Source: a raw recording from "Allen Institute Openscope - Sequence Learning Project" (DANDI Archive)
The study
Head-fixed mice on a running wheel passively watch three 2 s natural movie clips (A, B, C) while two-photon microscopy images four visual cortical areas at two depths each. It asks whether cortical neurons come to predict a learned sequence. Random-order sessions come before and after A-B-C training.

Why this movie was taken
One recording of many, not chosen for its content; random order, no earlier training on record. Awake male mouse 695164, 136 days, Cux2-CreERT2;Camk2a-tTA;Ai93 (GCaMP6f in upper-layer excitatory neurons, brighter when a cell fires). V1, 179 µm deep, 26 min into the session. Left: fluorescence. Right: dF/F against each pixel's clip median, 0 to +122%; flickering speckle is noise. 142 frames, 0-59.32 s, 4 raw frames averaged each (about 0.42 s), so fast events blur. Motion-corrected, smoothed, 1.21 µm/pixel; single plane. Onsets (s; g = grey): B -1.3, C 0.7, g 2.7, 4.7, 6.7, C 8.7, g 10.7, B 12.8, g 14.8, 16.8, C 18.8, A 20.8, 22.8, B 24.8, 26.8, A 28.8, g 30.8, C 32.8, 34.8, B 36.8, g 38.8, B 40.8, 42.8, C 44.8, A 46.8, B 48.8, g 50.8, B 52.8, 54.8, g 56.8, A 58.8. Running (cm/s, 3 s means): 0 12 8 8 14 3 16 8 3 20 20 16 12 1 20 14 0 0 0 0.

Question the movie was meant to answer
Which V1 cells, if any, change activity during the clips, grey screen or running, and when?

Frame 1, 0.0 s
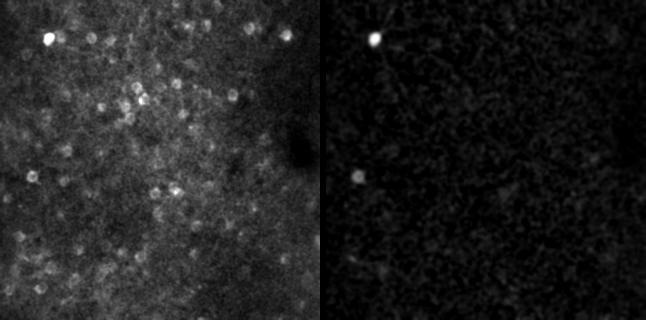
This is a single plane through upper layer 2/3 of mouse V1, where excitatory pyramidal neurons combine thalamic and layer 4 visual input with recurrent, feedback and locomotion-related signals. Strong local inhibition usually keeps firing sparse in this layer. Spikes let calcium into the soma, and GCaMP6f reports it within tens to hundreds of milliseconds, then fades over roughly a second at most after a brief burst. Many somata appear as rings because the indicator fills the cytoplasm and is largely kept out of the nucleus; the haze between them is neuropil, and the dark gap at one edge is probably a blood vessel.

The recording asks which neurons follow the clips, grey screen or running, before any sequence training on record. Clip B has been on for about 1.3 s and the mouse is, on average, still. The population is sparsely active: one soma is far above its own median and a second, ring-shaped one is moderately raised, while nearly all other labelled cells stay near baseline. Their resting brightness reflects expression as well as activity, so bright rings alone do not mean firing. Both active cells could be responding to B, but the movie starts mid-clip, so their onset is unseen and spontaneous firing is equally possible. Later B presentations will test this.

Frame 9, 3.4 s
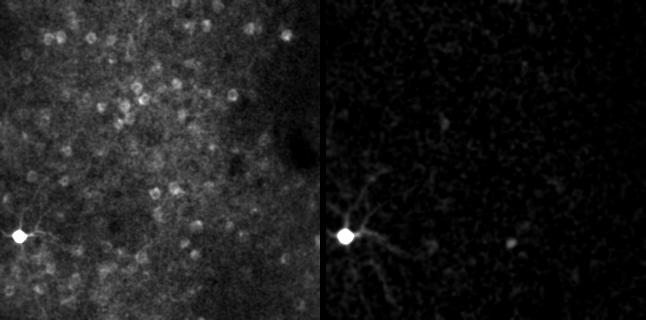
Small, rapidly changing sets of V1 neurons fire as the scene moves from clip B through C to grey. Of the two cells active during B, the brightest fades by 0.4 s while the ring-shaped one rises further; both are near baseline by 1.3 s, shortly after C begins. Different somata then rise modestly, including one beside the dark gap that stays raised through 1.7 s, joined by a mid-left neuron 1.0 s into C. Thin dendrites also light up at 1.3 s around a faint, blurred central soma, so their parent cell probably lies partly outside this plane.

Around the switch to grey at 2.7 s, three other cells are active by 2.9 s. Two then fade, but one climbs to the display ceiling, with its dendrites outlined at 3.4 s. This suggests a burst whose back-propagating spikes let calcium into the dendrites. Clip offset, a late C response, the start of running (0 to 12 cm/s across 3 s averages) or spontaneous firing could each explain it; one trial cannot separate them.

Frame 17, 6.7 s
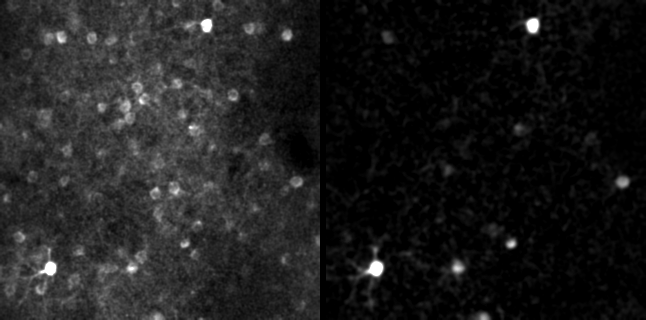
Under unchanging grey, V1 neurons keep firing, and more are active than during the B and C clips. The earlier burster's dendrites dim by 4.6 s, before its soma, which reaches baseline only by about 6.7 s. Thin dendrites probably clear calcium faster because of their high surface-to-volume ratio. The slow somatic decline suggests a large calcium load or some continued firing, and a display ceiling hides its true peak.

A small soma stays raised from 3.8 s onward, fitting repeated spiking. A cell in the upper field rises sharply at 5.0 s, with dendrites outlined by 5.5 s; a neighbour of the first burster follows at 6.3 s and shows dendrites at 6.7 s. A cell below the dark gap rises, dips and rises again, so it probably fired at least twice.

These staggered onsets argue against a shared response to grey onset. Running averages 12 then 8 cm/s, and in other V1 recordings locomotion raises excitability, but spontaneous firing remains equally plausible.

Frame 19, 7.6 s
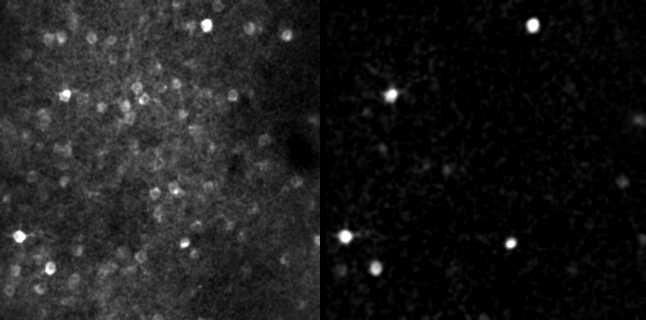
Firing keeps passing between individual V1 neurons under steady grey, with no coordinated wave. A new cell in the upper field switches on, faint at 7.2 s and strong by 7.6 s. At the same time the first burster fires again: it was near baseline at 7.2 s and returns to the display ceiling within a single 0.4 s step, with short proximal processes. Nothing changed on the screen, so shared input or chance could explain the near-coincidence. A second burst 4.7 s after the first, with no clip nearby, makes spontaneous firing likelier for this neuron and weakens clip offset as the cause of its first burst.

The neighbour of the first burster loses its dendritic signal by 7.2 s while its soma is still at the display ceiling, then the soma dims. This second example supports faster calcium clearance in thin dendrites. The cell below the dark gap brightens again at 7.2 s and falls by 7.6 s, while the upper-field burster and the small soma stay high. Both have outlasted a single brief transient, so they are probably still spiking. Running averages 8 cm/s, too coarsely timed to match to any onset.

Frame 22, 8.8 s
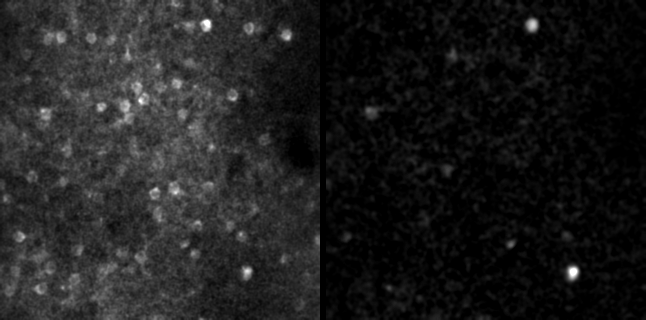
V1 activity thins toward the end of the grey period as most of the recent bursters stop firing at different times. One of the two strong upper-field cells drops close to baseline by 8.0 s. The first burster, which fired again at 7.6 s, stays at the display ceiling at 8.0 s, then falls steeply by 8.4 s, so this second burst was much shorter than its first. The small soma dims, recovers slightly at 8.4 s and is faint by 8.8 s, so its long run of probable repeated spiking is ending. The other upper-field cell dims but never reaches baseline, and is a little brighter at 8.8 s, suggesting further spikes.

A new cell in the opposite lower corner turns on by 8.0 s, peaks near 8.4 s and remains strong. It starts well before clip C at 8.7 s, so C did not trigger it. Only a weak rise in one soma at 8.8 s coincides with C onset, too early and too small to call a visual response.

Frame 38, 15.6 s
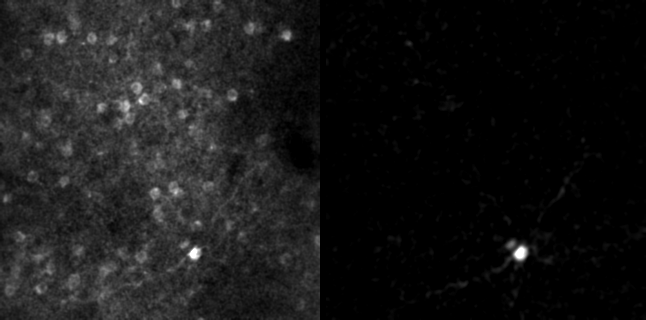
V1 answers the second clip C with several of the neurons it used in the first, in a similar order. At 9.3 s, 0.6 s into C, the same thin dendrites and blurred central soma light up. At 9.7 s the cell beside the dark gap is at about +110% and the mid-left neuron at about +90%, close to their delays in the first C. By 10.1 s they fade and two upper-field cells are strong, one with a long thin dendrite lit; the other also rose at this moment of the first C. Different cells thus probably follow different moments of the clip. All but weak signals are gone by 10.9 s, just after grey returns.

Firing resumes without a clip: at 12.2 s a neuron in the central cluster is bright with its dendrites, and the small soma is active again. Mostly different cells fire during B at 13.5 and 14.3 s, but one at 14.3 s is the upper-left neuron that was bright at nearly this point of B as the movie began, a B candidate.

At 15.6 s, 0.8 s after B ends, one lower-field neuron dominates, its dendrites outlined for probably more than 100 µm, as expected if a strong burst back-propagates. B offset, slowing (14 to 3 cm/s averages) or spontaneous firing could explain it.

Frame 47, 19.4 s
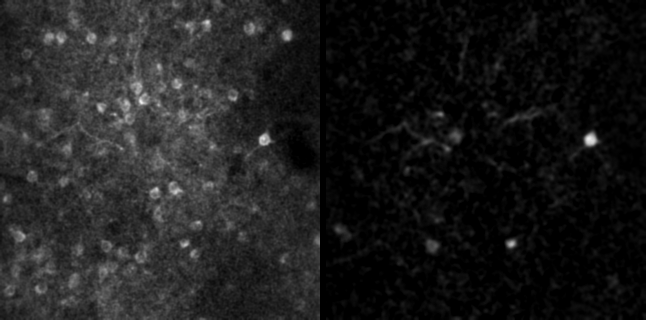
V1 keeps handing firing from cell to cell through the grey period, then starts clip C with the same neurons a third time. The lower-field burster stays at the display ceiling at 16.0 s and is faint by 16.8 s. The first burster, at the left edge, is then strong with a process lit, and stays active past 18 s. The upper-field cell that burst at 5.0 s is strong again from 17.7 to 18.5 s but near baseline by 19.4 s. The small soma peaks at 18.5 s while the neighbouring burster rises weakly. All these start before C, so C did not trigger them.

The cell beside the gap is quiet at 18.5 s and strong at 19.4 s, 0.6 s into C, as in both earlier C showings, strengthening it as a C-responsive candidate. The thin dendrites around the blurred central soma light up at the same moment, in the same pattern as at 1.3 and 9.3 s. Their repeat at one point of the clip, with the rest of the field undisturbed, argues for firing of a cell lying partly outside the plane rather than movement in depth. Running also rises (3 to 16 cm/s averages), but the mouse was on average still early in the first C, so running is not needed.

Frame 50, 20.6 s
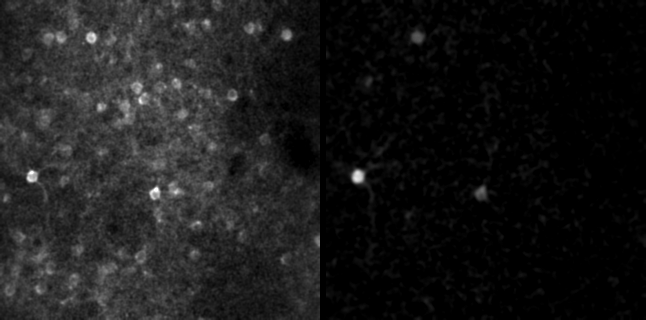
V1 continues a reproducible sequence through the second half of clip C, different cells taking over as the early ones fall silent. The cell beside the dark gap dims at 19.8 s and is near baseline by 20.2 s, so it fires early in C rather than throughout it. The mid-left neuron is strong only at 19.8 s, 1.0 s into C, the same delay as in the first two C showings.

At 20.2 s, 1.4 s into C, an upper-field cell is strong, with a short process lit, while a central-cluster cell and the ring-shaped left-side neuron are moderate. The first two are the pair that followed at this moment of the second C. By 20.6 s the upper-field cell dims, the central cell is silent, and the left-side neuron brightens with its dendrites outlined. A lower-central neuron joins in. This repeated order fits neurons tuned to successive features of the movie; in other mouse V1 recordings, movie responses are likewise brief and precisely timed (PMC8397750). Running (16 cm/s average) could change response strength but does not easily explain matched delays. The lower-central neuron has no such history, so it may be spontaneous.

The scattered dendrites all vanish by 19.8 s, consistent with fast calcium clearance after brief firing.

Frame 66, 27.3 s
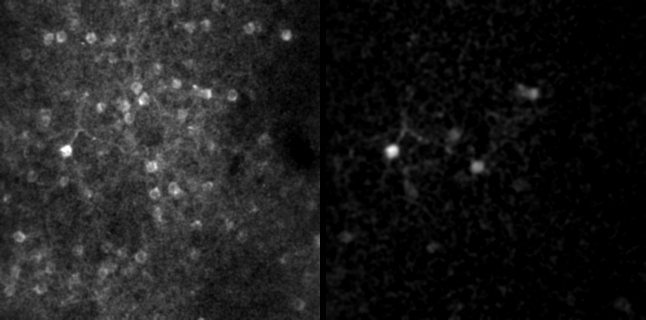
V1 fires differently when clips A and B repeat back to back, so most of this activity is not locked to those movies. The ring-shaped left-side neuron that began late in C is still at the display ceiling at 21.9 s, 1.1 s into clip A, and nearly dark by 22.7 s. A central neuron at 21.5 s and a lower-field cell at 21.9 s are also strong, but both are silent at the matching moments of the second A. The left-edge neuron raised at 22.7 and 24.0 s is the first burster, which also fired repeatedly under grey, so it is not selective for A.

The plane is almost silent 0.4 s into the first B. At 26.1 s a neuron with short tapering dendrites and a lower-corner cell are strong. The upper-field cell that fires late in C is active at 26.5 s, late in B, so it is not strictly selective for C. At 27.3 s, 0.5 s into the second B, a left-side neuron with branched dendrites, a central cell and an upper-field pair are active. The central cell also fired at this point of B at 13.5 s, but not in the first B here. Adaptation, unreliable responses, carry-over from the first B, or a running increase (3 to 20 cm/s averages) could explain the mismatch.

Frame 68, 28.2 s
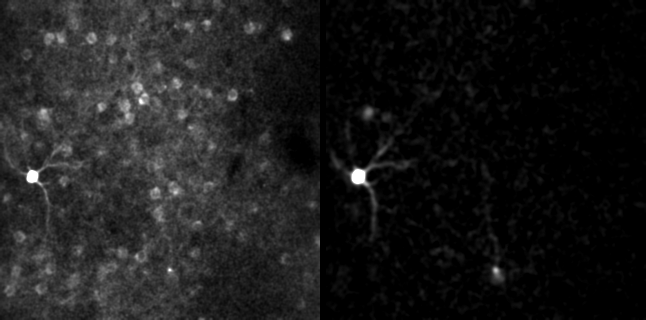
Firing moves to another V1 neuron late in the second clip B, as the cells active earlier in the clip fall quiet. The branched left-side neuron loses its dendritic signal by 27.8 s while its soma is still moderately raised, and both it and the central cell are near baseline by 28.2 s, as expected after brief bursts. Two neighbouring left-side neurons are active at 27.8 s, and only one stays raised.

Below them, the ring-shaped left-side neuron goes from baseline to the display ceiling in one 0.4 s step, with several dendrites lit around its soma. This probably reflects a strong burst that back-propagates into its basal dendrites. A thin process and a small spot in the lower field also light up, probably from a cell lying mostly outside the plane.

The burst comes 1.4 s into B, before A, so A did not trigger it. The same neuron was active at this point of B as the movie began, but it was silent in the first of these two B clips and fired from late C into A at 20–22 s, so any link to B is weak. The lower-corner cell, strong at nearly the same moment of the first B, is quiet, extending the mismatch between repeats. Running (20 cm/s average) or spontaneous firing could contribute.

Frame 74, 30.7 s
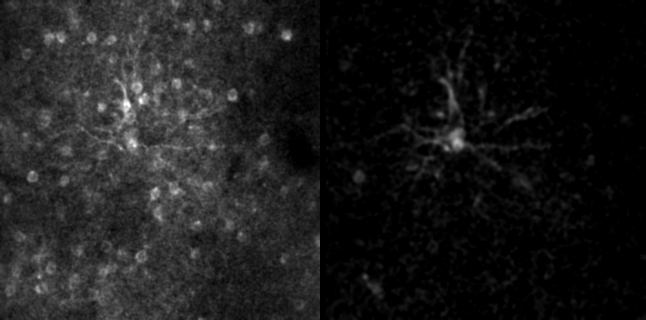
V1 stays nearly silent through most of this third clip A, then one neuron fires late enough to fill its dendritic arbor with calcium. The ring-shaped left-side burster loses its dendritic signal by 28.6 s and its soma fades by 29.4 s, but it brightens again at 29.9 s, so it probably fired a second burst during A. A small upper-field soma with short processes flashes at 29.0 s, 0.2 s into A. Two cells near the dark gap rise weakly at 30.3 s.

At 30.7 s, just before grey, many thin dendrites radiate from the blurred central soma with a thicker process, spanning probably 200 µm. Several branches are the ones that lit 0.5–0.6 s into each of the three C clips, so this is probably the same cell firing harder, and it is not strictly selective for C. The branches rival the soma in brightness, so this may be back-propagating spikes, dendritic calcium spikes, or a soma partly out of plane; overlapping neighbours are also possible. No cell active in the first two A clips repeats at a matching time, so A still has no good candidate. Running (20 cm/s average) could contribute.

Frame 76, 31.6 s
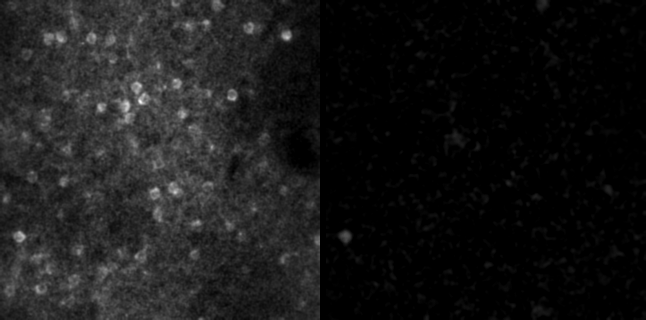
V1 falls almost silent as clip A gives way to grey at 30.8 s, and the neuron that lit its whole arbor proves to have fired only briefly. Its dendrites, including the thicker process, are nearly all dark by 31.1 s, while its soma is still moderately raised; by 31.6 s the soma is barely above baseline. This fits one short burst, with calcium cleared fastest from the thin branches, and argues against sustained firing. The lingering soma is blurred and shows no clear resting ring, so it probably lies partly outside the plane; a small shift in depth could also have helped hide the branches.

The two weaker left-side signals end by 31.1 s, and a cell at the upper edge is weakly active then and fading by 31.6 s. A left-edge neuron turns on moderately at 31.6 s, about 0.8 s into grey, possibly by chance. Running still averages 20 cm/s, so fast running alone does not keep this population broadly active.

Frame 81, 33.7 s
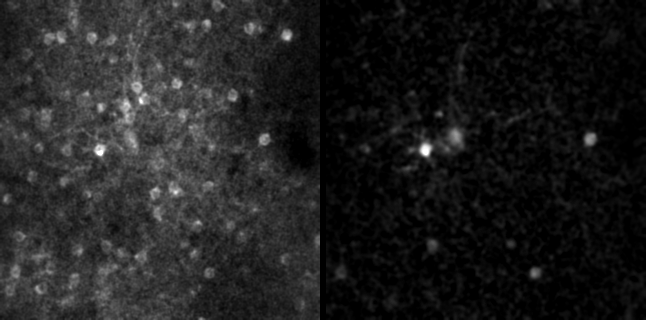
V1 goes from near silence under grey to its familiar early-C set about a second into clip C. During grey the left-edge neuron fades by 32.0 s. The upper-edge cell peaks at 32.4 s, then a nearby upper-field cell lights up as C begins and is back near baseline by 33.2 s, too early and brief to credit to C.

By 33.7 s, 0.9 s into C, the cell beside the dark gap is clearly raised, as in all three earlier C clips, strengthening the case for a visual response; the repeat of C at 34.8 s will test it.

The mid-left neuron jumps from baseline to near the display ceiling in one step. It has now fired about 1.0 s into all four C clips, a second C-responsive candidate. The blurred central soma that lit its arbor late in A rises again from 33.2 s, with thin processes outlined, so it is active early in C a fourth time but is not selective for C. A lower-field cell also climbs. Background signal rises too, probably from neuropil activity, since the resting image shows no sign of a depth shift. Running averages 16 cm/s.

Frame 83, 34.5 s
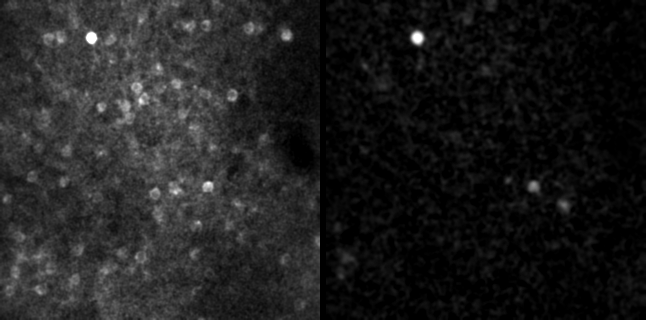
V1 replaces its active set midway through clip C, in the order seen before. The cell beside the dark gap falls close to baseline by 34.1 s, 1.3 s into C, matching its early rise and fall in the earlier C clips and so strengthening it as a C-responsive candidate. The mid-left neuron fades more gradually and is silent by 34.5 s. The blurred central soma and the extended thin processes also dim sharply by 34.1 s, consistent with calcium clearance after brief firing.

An upper-field neuron jumps from baseline to strong at 34.1 s, with a process lit below it. By 34.5 s that process is nearly dark while the soma is at the display ceiling, again fitting faster dendritic clearance after a burst. It is the same cell that was strong 1.4 s into the second and third C clips, so it is a candidate for a later moment of C. It was also active late in the B clips before 0.8 and 26.8 s, perhaps because both clips contain a feature it prefers.

Two right-of-centre cells rise moderately at 34.5 s, before C repeats, so the repeat did not trigger them. Running averages 16 cm/s, but it varied across earlier C clips, so it does not explain the shared timing.

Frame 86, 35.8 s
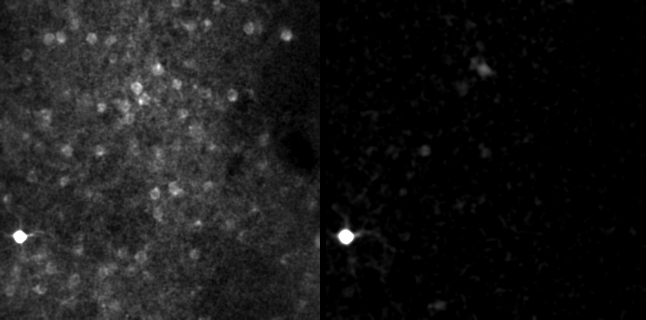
When clip C repeats back to back, V1's early C-responsive cells barely answer. The cell beside the dark gap is faintly raised at 35.3 s (about +20%) and at baseline by 35.8 s, whereas it reached +60 to +110% in every earlier C. The mid-left neuron is faint at 35.8 s, 1.0 s into the repeat, after nearly reaching the ceiling in the previous showing, and the central arbor stays dark. A joint weakening at the usual delays fits adaptation to the repeated clip better than earlier coincidences, though variable response strength could also explain it.

The upper-field burster drops from the display ceiling to near baseline by 34.9 s, so it fired briefly. One right-of-centre cell brightens further then, a neighbour joins it, and both are near baseline by 35.3 s.

The first burster, at the left edge, is moderate at 35.3 s and reaches the ceiling by 35.8 s with thin dendrites lit around it. Its growing signal suggests spiking that builds into a burst, with calcium entering its branches. The onset follows C by about 0.5 s, but this neuron has fired under grey and A and was quiet at this point of earlier C clips, so spontaneous firing is likelier.

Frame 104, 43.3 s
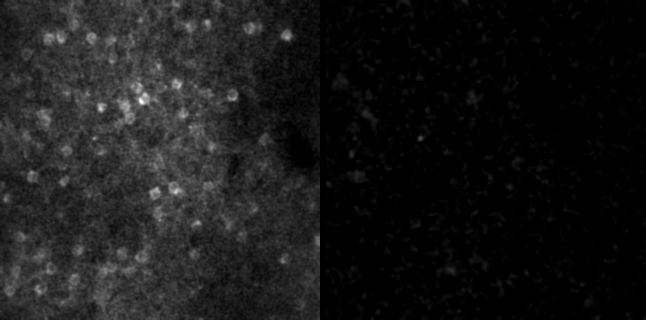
V1 completes the repeat of C with the upper-field neuron that follows late in the clip, then passes brief firing between single cells and falls almost silent early in a repeat of B. That neuron is at about +60% at 36.2 s, 1.4 s into C, its usual delay, so the repeat weakened the early C cells more than this one. The left-edge burster is near baseline by 37.0 s. A neuron right of centre is then at the display ceiling, but it was rising at 36.6 s, before B, so B did not start it. The central arbor lights up with its modestly raised soma only 0.2 s into B, again outside C.

The upper-left neuron, with dendrites lit, dominates at 38.3 s, 1.5 s into B, the delay at which it fired at 14.3 s and close to that at 0.0 s, making it the best B candidate. A different lower-field cell is strongest at 39.5 s and another at 40.8 s, as B starts. Three left-side cells are moderate at 42.1 s, 1.3 s into B, an edge cell flashes at 42.5 s, and all fade by 43.3 s; the upper-left neuron stays quiet, so its response is unreliable.

Near-silence comes 0.5 s into the second of two B clips, the same point at which several neurons fired at 27.3 s, and running was rising both times (1 to 20 cm/s averages now). Neither clip order nor running reliably recruits those cells.

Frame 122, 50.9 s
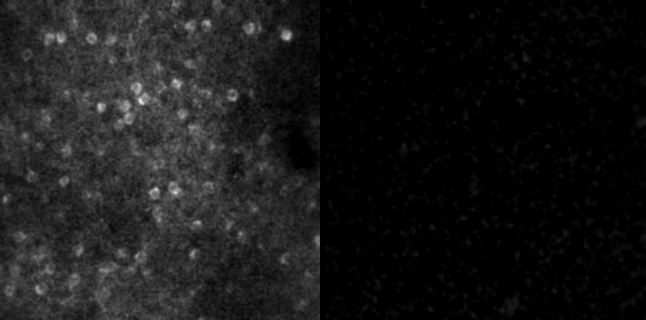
The early C-responsive cells return, so V1 now shows clear evidence of a clip-linked response. The cell beside the dark gap is quiet at 44.6 s, strongest at 45.4 s (0.6 s into C), still raised at 45.9 s and near baseline by 46.7 s, matching its earlier timing. It has responded strongly in five of six C showings and only faintly in the immediate repeat, which makes adaptation a plausible reason for the miss. The thin dendrites and blurred central soma light up with it at 45.4 s. The upper-field neuron follows at 46.3 s, about 1.4 s into C, as in the four previous showings. The mid-left neuron stays silent this time, so individual responses are not guaranteed. Running averaged 0 cm/s at the first C and 14 now, so locomotion seems unnecessary.

Other cells fire briefly without such consistency. The ring-shaped left-side neuron is strong from 44.2 s, late in B, and silent by 45.9 s. Two distinct left-side neurons are moderate in turn, during A (48.0 s) and early in B (49.6 s). The plane is almost silent at 50.9 s, just after grey returns. The mouse has stopped, which could lower excitability, but similar quiet also occurred during fast running.

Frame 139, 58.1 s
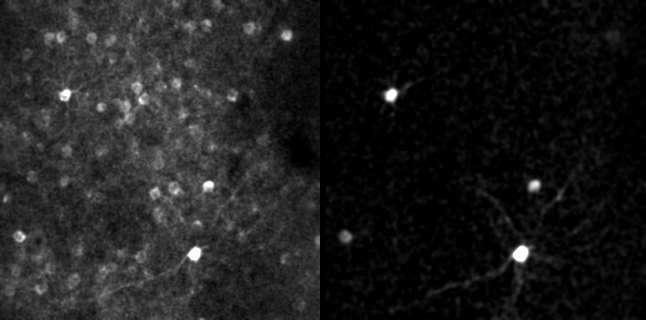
V1 neurons burst strongly while the mouse stays still, so locomotion is not needed, and stopping is a poor explanation for the silence at 50.9 s. A lower-corner cell turns on at 51.3 s, 0.5 s into grey, stays high past 52.2 s and dims by 53.4 s. It also fired from 39.1 s, just after another B gave way to grey, but not at 14.8 s, so it is a weak offset candidate.

The two B clips share cells but at shifted times. A central neuron is active 0.6 s into the first, as at similar points of B at 13.5 and 27.3 s. The branched left-side neuron is strong 1.1 s into the first and moderate 0.7 s into the repeat; it has fired clearly only in B. The upper-left neuron is active 1.5 s into the first and 0.7 s into the repeat. It has now been strong in five of ten B showings and never outside B, apart from fading signal, making it the best B candidate, though its timing varies.

Near-silence returns at B offset. At 57.6 s, 0.8 s into grey, the lower-field neuron that burst at 15.6 s is at the display ceiling, with several dendrites lit for probably more than 150 µm by 58.1 s, as expected from a back-propagating burst. The delay after B matches 15.6 s, but it did not fire after the B clips ending at 38.8 and 50.8 s, so any offset response is unreliable. A right-of-centre cell active in the second B fires again under grey, so it is not clip-specific.

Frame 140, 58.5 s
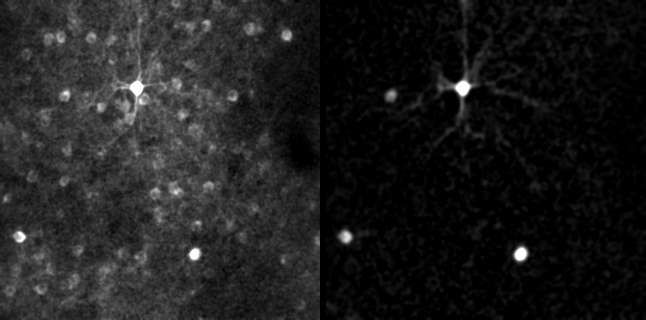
A second V1 neuron now bursts strongly enough to light its dendrites while the mouse stays still under grey. An upper-field pyramidal cell, a resting ring at 58.1 s, reaches the display ceiling in one 0.4 s step, with branches radiating on all sides over probably more than 200 µm. Because the plane cuts across the cortex, most are probably basal or oblique dendrites, filled with calcium as spikes back-propagate from the soma. The burst precedes clip A at 58.8 s, so A did not trigger it.

Other cells follow their own time courses. The lower-field burster's dendrites are dark while its soma remains at the ceiling, again fitting faster clearance in thin branches. The left-sided upper-field cell that first fired at 7.6 s, bright again at 58.1 s, falls to moderate and loses its process, and the right-of-centre cell returns to near baseline. The movie's first burster, at the left edge, instead brightens, so it is probably still spiking. With screen and running steady, spontaneous or recurrent activity is the likeliest source of this handover.

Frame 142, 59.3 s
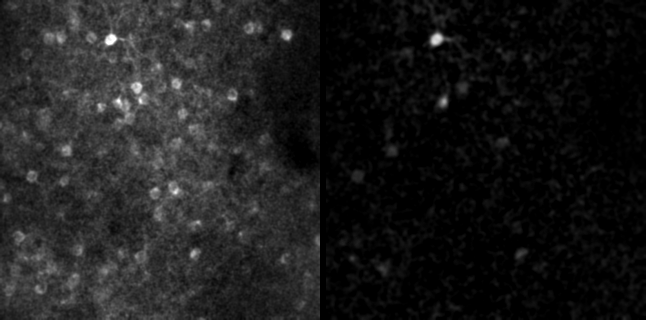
V1 hands firing to a new neuron as clip A replaces grey, while the bursters fall silent. The upper-field burster's dendrites go dark by 58.9 s and its soma is only faintly raised by 59.3 s, so the burst was short despite reaching the whole arbor. The lower-field burster fades in step. The left-edge burster drops almost to baseline by 58.9 s, so its renewed spiking was brief too.

Another upper-field soma jumps from baseline to strong by 59.3 s, about 0.5 s into A, with a thin process lit. A small soma next to the fading burster also brightens, but was already faintly raised at 58.9 s. The timing allows A to drive the new cell, but it was silent in all four earlier A clips and is not the soma that flashed early in A at 29.0 s, so it is at best an unreliable A responder. With the mouse still, running is an unlikely cause. The cell beside the dark gap, with the mid-left and upper-field neurons that follow it, remains the best clip-linked evidence, for C. Firing under grey and in A looks mostly spontaneous.

